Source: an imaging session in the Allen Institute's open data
# A motor cortex neuron earns water by changing when it bursts

A mouse was given a water spout that moved only when one chosen neuron in its motor cortex was active. It missed 7 of the first 18 trials and then succeeded 79 times in a row. The obvious explanation is that the neuron became more active, and against those first trials it did. But it ended up about as active as it had been a few minutes earlier, when the mouse had nothing to do. At rest the cell burst at irregular times. When the task began it burst less than half as often. It then came back with about one burst per trial, placed where a burst would move the spout.

Its neighbours changed far more in how much they fired. Two of the busiest cells at rest shut down, and nearly silent cells took up places in the trial. One neighbour, which switched on in the pause before each trial, gave some warning of how well that trial would go. All of this comes from 27 hand-picked cells in one session in one mouse.

## The circuit and the task

Layer 2/3 of primary motor cortex is a network of interconnected excitatory and inhibitory neurons. It receives input from sensory cortex, frontal cortex and thalamus, and it drives the deeper cells that send commands to the brainstem and spinal cord. In ordinary motor learning it is hard to say which of its neurons matter. A brain-computer interface settles that by making reward depend on a single cell, the conditioned neuron. Mice learn this version of the task within tens of trials, and the conditioned neuron tends to change more than the cells around it (Daie and colleagues, 2026, preprint, PMC12991118).

Here the cells lay 125 micrometres deep, near the top of layer 2/3, in an adult male mouse whose excitatory neurons made the calcium indicator GCaMP6s. They were imaged about 19 times a second, for 3 minutes of rest and then 16 minutes of task. Signals are given as a percentage rise in fluorescence above a cell's quiet level. A "burst" of the conditioned neuron is a distinct calcium peak above 65%, presumably several spikes.

On each of 97 trials the spout withdrew and a sound marked the start. The spout then stepped towards the mouse whenever the conditioned neuron was bright enough, with a delay of about 0.1 s. Nine steps within 10 s brought it into position, and a lick released water. The next trial began about 6 s later, provided the neuron had been quiet for half a second. Each pause included 1 to 3 s of blue light, which the protocol calls photostimulation without naming a target. The mouse's earlier training is not recorded, but it collected water promptly on the first trial, so it probably knew the game already.

## The conditioned neuron spreads its bursts across trials

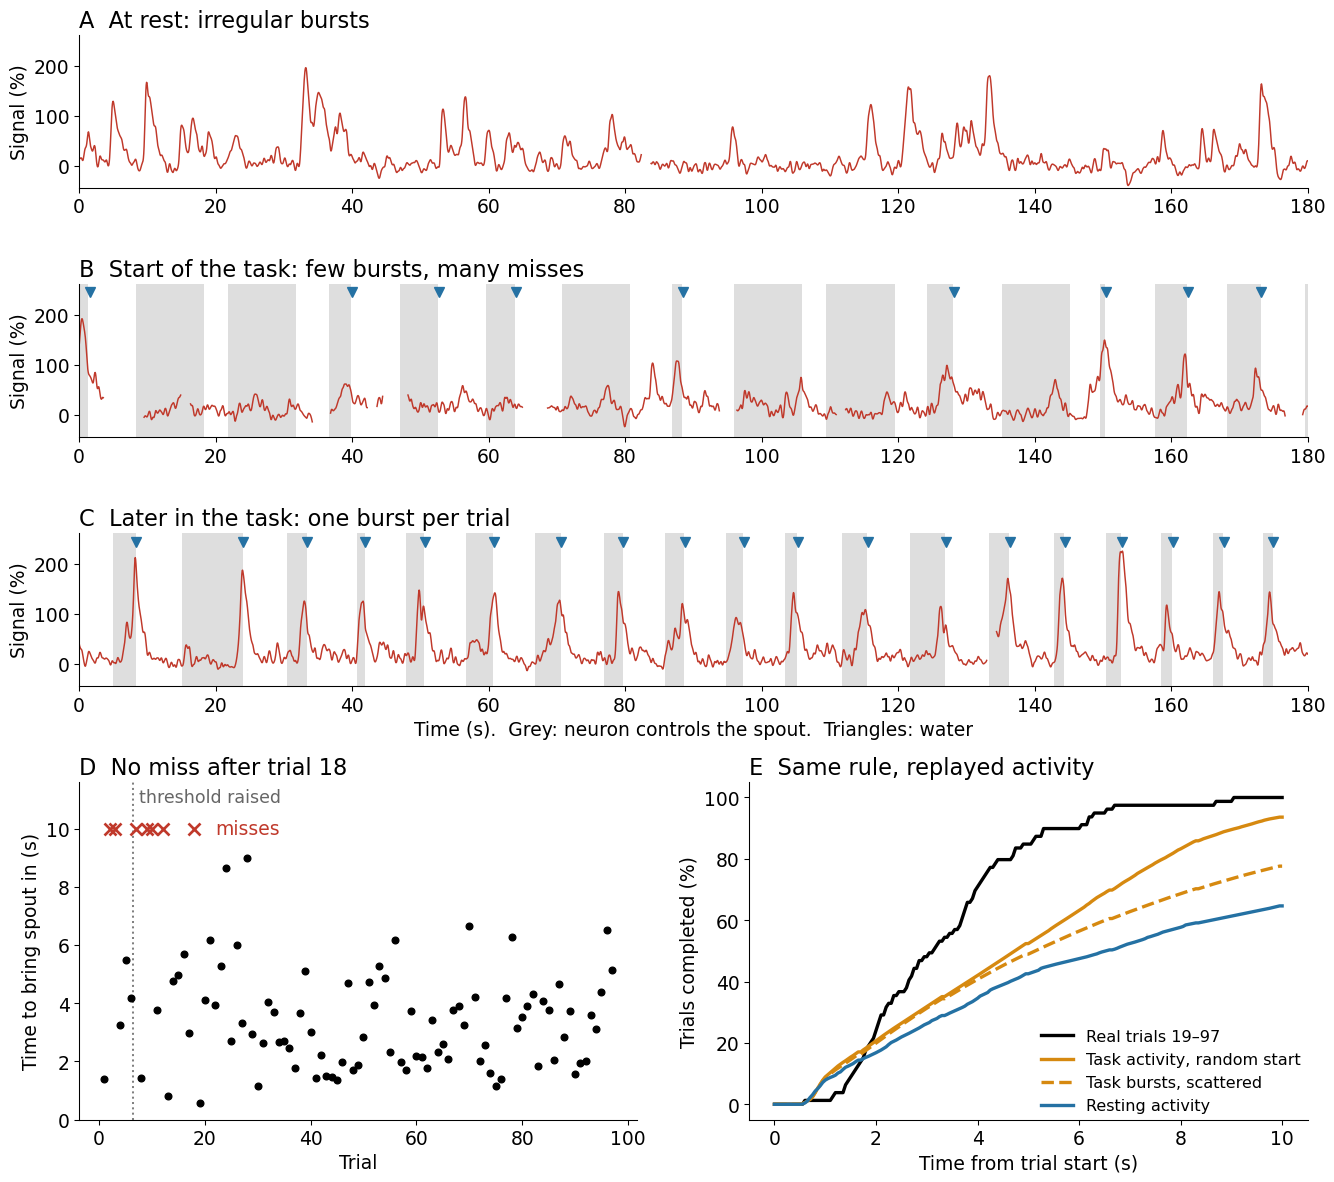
At rest the conditioned neuron burst 8.6 times a minute (panel A). Over trials 2 to 18 it managed only 3.5 a minute, including a stretch of more than a minute with no detected burst (B). From trial 19, less than four minutes into the task, it burst 6.6 times a minute and the mouse never missed again (C, D). Its mean signal was then 28% above its quiet level, the same as at rest when each period is judged against its own quiet level. The typical burst was somewhat larger, about 125% against 100%, but that difference was uncertain.

The clear change was in spacing. At rest, 13 of 23 intervals between bursts were shorter than 5 s, about what random timing would give. After trial 18, only 5 of 81 were. The cell burst 17 times a minute while it controlled the spout and 0.9 times a minute otherwise, and 69 of the 79 trials held exactly one burst. Typically seven of the nine steps came in the last second of the approach. The cell's average rise in the first seconds after the cue tripled, from 15% in the early trials to 48% after trial 40.

Spacing matters because irregular bursts leave long gaps. Fed through a model of the spout that reproduces the real trials, the resting activity would have succeeded on only 60 to 66% of trials (E). The later task activity would have succeeded on about 95% even with trials starting at random moments, taking a median of about 5 s. Scattering those same bursts at random times lowered success to 78%. Even spacing, itself a product of the trial cycle, thus accounts for about half of the advantage over rest. Alignment with the trial adds speed, since with the real start times the mouse needed only 3.1 s.

The task did not simply get easier. The threshold brightness for moving the spout was raised around trial 7 and never lowered. Five of the seven misses came after that rise, and in the model three of them would have succeeded under the old rule. All the signals crept upward by a small amount, which helped late in the session, but the creep had not begun by trial 19. Without it the modelled success rate is still about 90%. Measured brain motion explained 3% of the neuron's variance, and quiet neighbours rose only 3% during its bursts.

One plausible mechanism is that the cell came under an input that turns on with the trial and off with drinking. Each effective burst ends its own trial, so such an input would yield one burst per cycle without any internal clock. Whether synapses changed is unknown. The cell might instead have recovered from an initial suppression, or the mouse might have found a posture or movement that recruits it.

## Rest and task use different cells

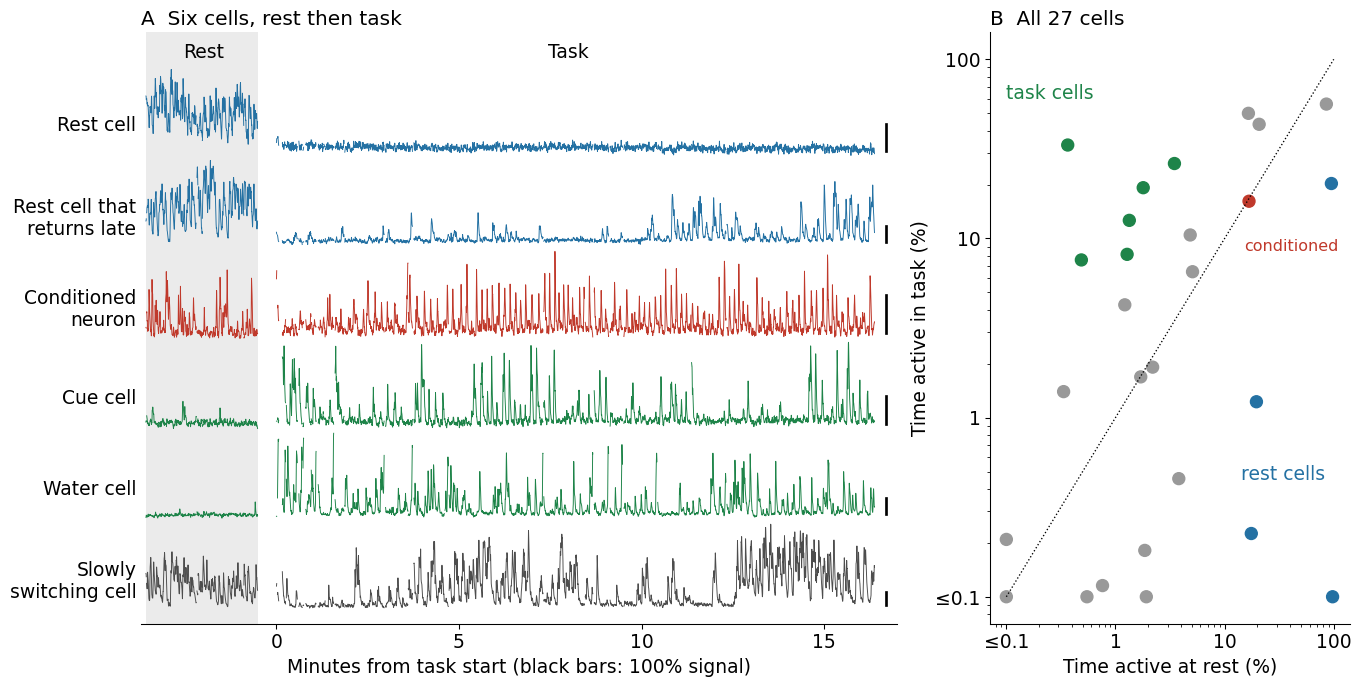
Sixteen of the 27 cells were active, meaning above 50%, for at least a twentieth of the time in one condition or the other. Ten of these changed their active time at least fourfold between rest and task. Four fell and six rose.

The extremes were nearly absolute. One cell was active for 97.5% of the rest period and essentially never during the task. Another fell from 95% to 20%, and two more from nearly 20% to about 1% or less. In the other direction, one cell rose from 0.4% to 33% and another from 2% to 19%. The average across cells moved little, from 15% to 12%. The conditioned neuron, at 17% and 16%, was among the least changed.

A cell's activity at rest was therefore a poor guide to its activity in the task. The rank correlation between the two was 0.30, against 0.94 between the two halves of the task. Focal depth was poorly determined at rest, but its median differed by less than a micrometre between conditions, and the two busiest rest cells were far brighter at rest even at matched depth. One of them later resumed large transients, so it had not left the image. The fully silenced cell offers no such proof.

Opposite changes in neighbouring cells are known from layer 5 of motor cortex. There, movement quiets some neurons by reducing their voltage fluctuations and excites others through a drive that depends on noradrenaline (Schiemann and colleagues, 2015, PMC4451462). A similar change of state could explain this exchange, although posture could too. It also suggests a reading of the conditioned neuron's slow start. Its resting bursts may have depended on the same conditions that sustained the rest cells, and the task removed them.

## Cue cells respond whether or not the trial succeeds

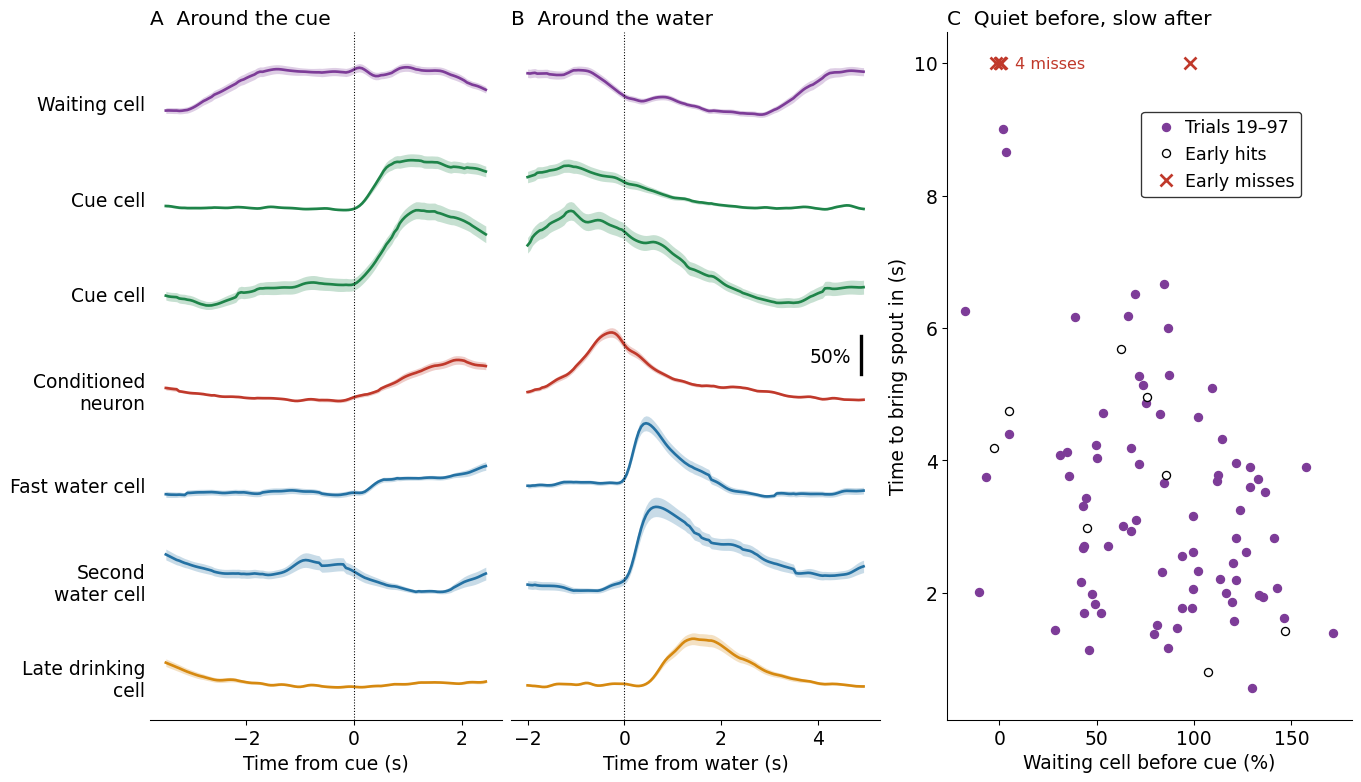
Twelve cells, including the conditioned neuron, followed the trial cycle strongly. Their average signals swung by about 40% or more, far beyond chance, with the same shape on odd and even trials (correlations of 0.86 or higher). Together they covered the wait, the approach and the drinking. Panels A and B show seven of them.

Three cue cells came on at the start of the trial. They reached half their peak in 0.3 to 0.5 s, ahead of the conditioned neuron's 0.9 s, and peaked at 40 to 98%. On slow trials they were still raised 3 to 4 s later. They could be responding to the sound, to the spout's withdrawal or to the mouse's own reaction. Each was unreliable, responding on 34, 52 and 70% of trials. All three responded together on 12%, about what independent cells would give, and at least one responded on 87%. The group marked the trial much better than any member did.

These cells look like natural drivers of the conditioned neuron, but the evidence is against a simple relay. Two of them responded about as strongly in the first 18 trials as later, although the third grew along with the conditioned neuron, from about 35% to 85%. Each responded on some of the five measurable misses, at times by well over 100%. In none of the three did a larger response bring the spout in sooner.

Nor did any recorded neighbour clearly announce the burst itself. Bursts began a median of 1.4 s after the cue, with the middle half spread from 0.8 to 2.6 s. Compared with trials on which the cell was still waiting at the same moment, only one cue cell hinted at an extra rise beforehand, too weakly to trust among 26 candidates. The burst was thus largely private to the conditioned neuron within this sample. A plausible guess is that a trial-start signal was available from the outset, and that the conditioned neuron and the third cue cell became more responsive to it.

## A waiting cell foreshadows the next trial

One cell ran ahead of the cue. It was low during drinking, at about 25%, and came on a median of 3.6 s after the water, or 2.4 s before the next cue. It held at about 80% through the start of the trial and fell in the last second before the next water. It switched on in 67 of 71 measurable pauses after trial 18. The moment of its onset did not correlate with the last lick or with the end of the blue light.

In the three measurable pauses among the first seven trials, this cell was silent. Its level before the cue then jumped to about 65% in trials 8 to 18, while the mouse was still missing, and reached nearly 90% by the end. That level carried information about the trial to come (panel C). On the 12 trials when the cell was quiet beforehand, below 25%, the mouse missed four times and the median trial lasted 7.5 s. On the other 80 measurable trials it missed once, and the median was 3.0 s.

Across all trials the rank correlation with trial duration was −0.38, narrowly the strongest of the 26 neighbours (p about 0.02, allowing for that search and for slow trends). It was −0.34 with the session's trend removed and −0.26 among the later trials alone. The effect is modest and leans on a few slow trials. The pre-cue levels of two cue cells predicted almost as well, at about −0.35, so the warning may reflect a shared state.

This resembles preparatory activity, the state that motor cortex enters before a movement. Daie and colleagues found that connectivity changes in this task were concentrated in neurons active before the trial, and proposed that learning reroutes their activity towards the conditioned neuron. The waiting cell is compatible with that account, but its activity was not enough for success. It averaged about 90 to 135% over the final seconds of each of the last four misses. Nothing here shows a connection between the two cells, and at rest they were barely correlated (below 0.2). The waiting cell could equally report that the mouse has finished drinking and is ready.

## Water cells tell a rewarded lick from a dry one

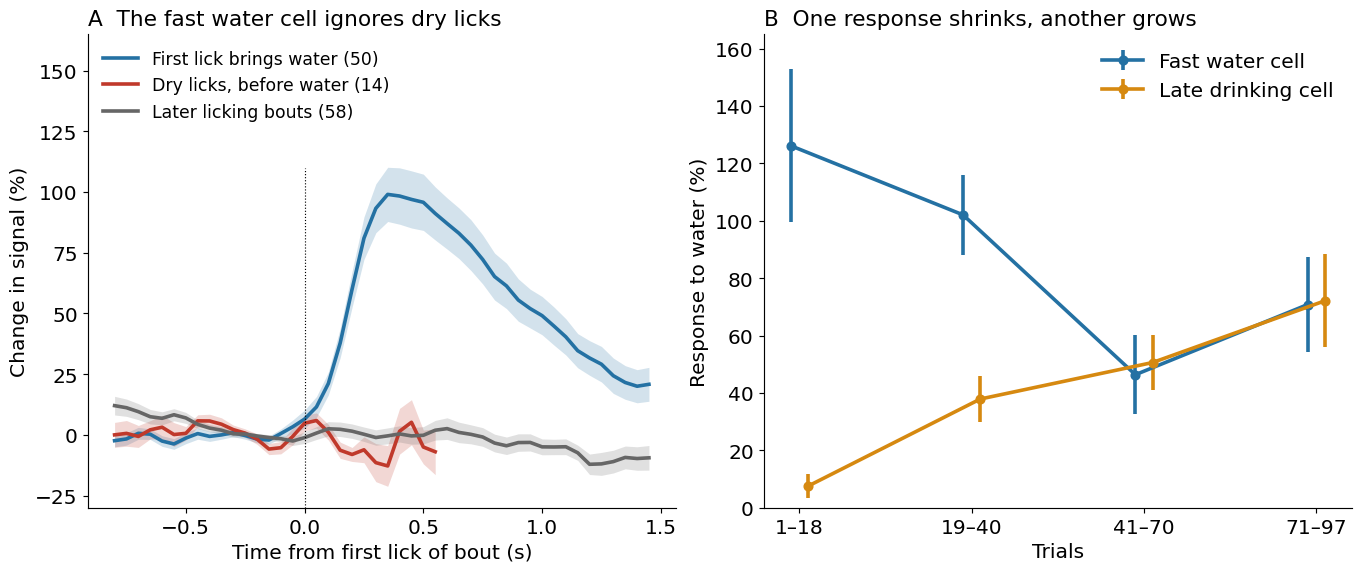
Water set off a second sequence. A fast water cell reached half its peak 0.20 s after delivery, and a second water cell at 0.28 s. Their average peaks were about 80% and 100%. Two weaker cells rose with them. A late drinking cell followed at 0.85 s.

In motor cortex the first suspect for such responses is the tongue. The mouse supplied a control by licking early on 14 trials, touching the spout about half a second before water became available. The fast water cell ignored these dry licks, changing by −5%. When water arrived on the same trials it rose by 91%, as much as on trials when the first lick was rewarded. It also ignored 58 renewed bouts of licking in the seconds after a reward (panel A). The second water cell showed the same preference less strictly, with 16% for dry licks and 65% for water.

These cells therefore mark something about delivery beyond the act of licking. The fast cell kept time with the water rather than with the spout's arrival a moment earlier. The trigger could be water on the tongue, the click of the valve or a change in mouth movement. Neither cell was devoted to water. The fast cell also rose by about 20% after the cue, and nearly half of the second cell's large transients came more than 3 s after the last delivery.

Reward-timed signals also occur in layer 2/3 of sensory cortex (Lacefield and colleagues, 2019, PMC7001879), so they may reflect a widely distributed input. Here they follow the start of the conditioned neuron's burst by about a second and a half, when a signal of success could help reinforce it. Whether they serve that purpose is a guess.

## The circuit keeps changing after performance has settled

Success was perfect from trial 19 onward, yet the response to water kept being redistributed (panel B above). The fast water cell's response halved, from 110% in the first 40 trials to 58% afterwards, while the second water cell's grew from 65% to 104%. The late drinking cell grew from 8% in the first 18 trials to 72% in the last 27, but it was halfway there by trials 19 to 40 and its later growth was uncertain. Opposite trends in simultaneously imaged cells argue against bleaching or a common change in gain.

The shrinking response might suggest a surprise signal that fades as reward becomes certain. However, it was no larger after slow trials than after quick ones. It did track how much the mouse went on to lick (correlation 0.37 with the slow trend removed), and licking declined from 18.5 to 14.3 licks per reward. Falling thirst is at least as good an explanation.

One of the rest cells points the same way. It was active for 8% of the first ten minutes of the task and 39% of the remainder. It returned mainly in the seconds after water, when it was active 57% of the time, against 16% while the spout was under neural control. Perhaps, as the mouse drank its fill, the circuit began to slip back towards its resting state between trials.

Another cell changed in blocks lasting minutes (the bottom trace of the rest and task figure). It was strongly active after the outcome on 1 of the first 18 trials, 20 of the next 28, 5 of the next 27 and 23 of the last 24. Its state did not predict the next trial's duration. It still gave occasional large transients in its quiet blocks, so it remained in view. But its signal was closely tied to the estimated brain position, and the blocks may reflect changes in the mouse's posture.

## What this session can and cannot say

The firmest result is that one neuron went from irregular bursts to one burst per trial, and so supported unbroken success with about the same total activity as it had at rest. Judged only against the first trials, the same change would look like a plain increase in firing.

The cells were chosen by the experimenter, so their proportions do not describe the layer, and three minutes is a short sample of rest. No record of body movement or arousal was available. Image tracking failed for about 5% of the task, mostly when the second water cell flared, and those moments are left out. The failures overlapped parts of three early misses, but not the other four. The blue light coincided with a dip of about 3% in nearly every signal, which looks instrumental. But the mouse had been injected with an unidentified virus, so an optogenetic effect on activity in the pauses, or on learning, cannot be excluded.

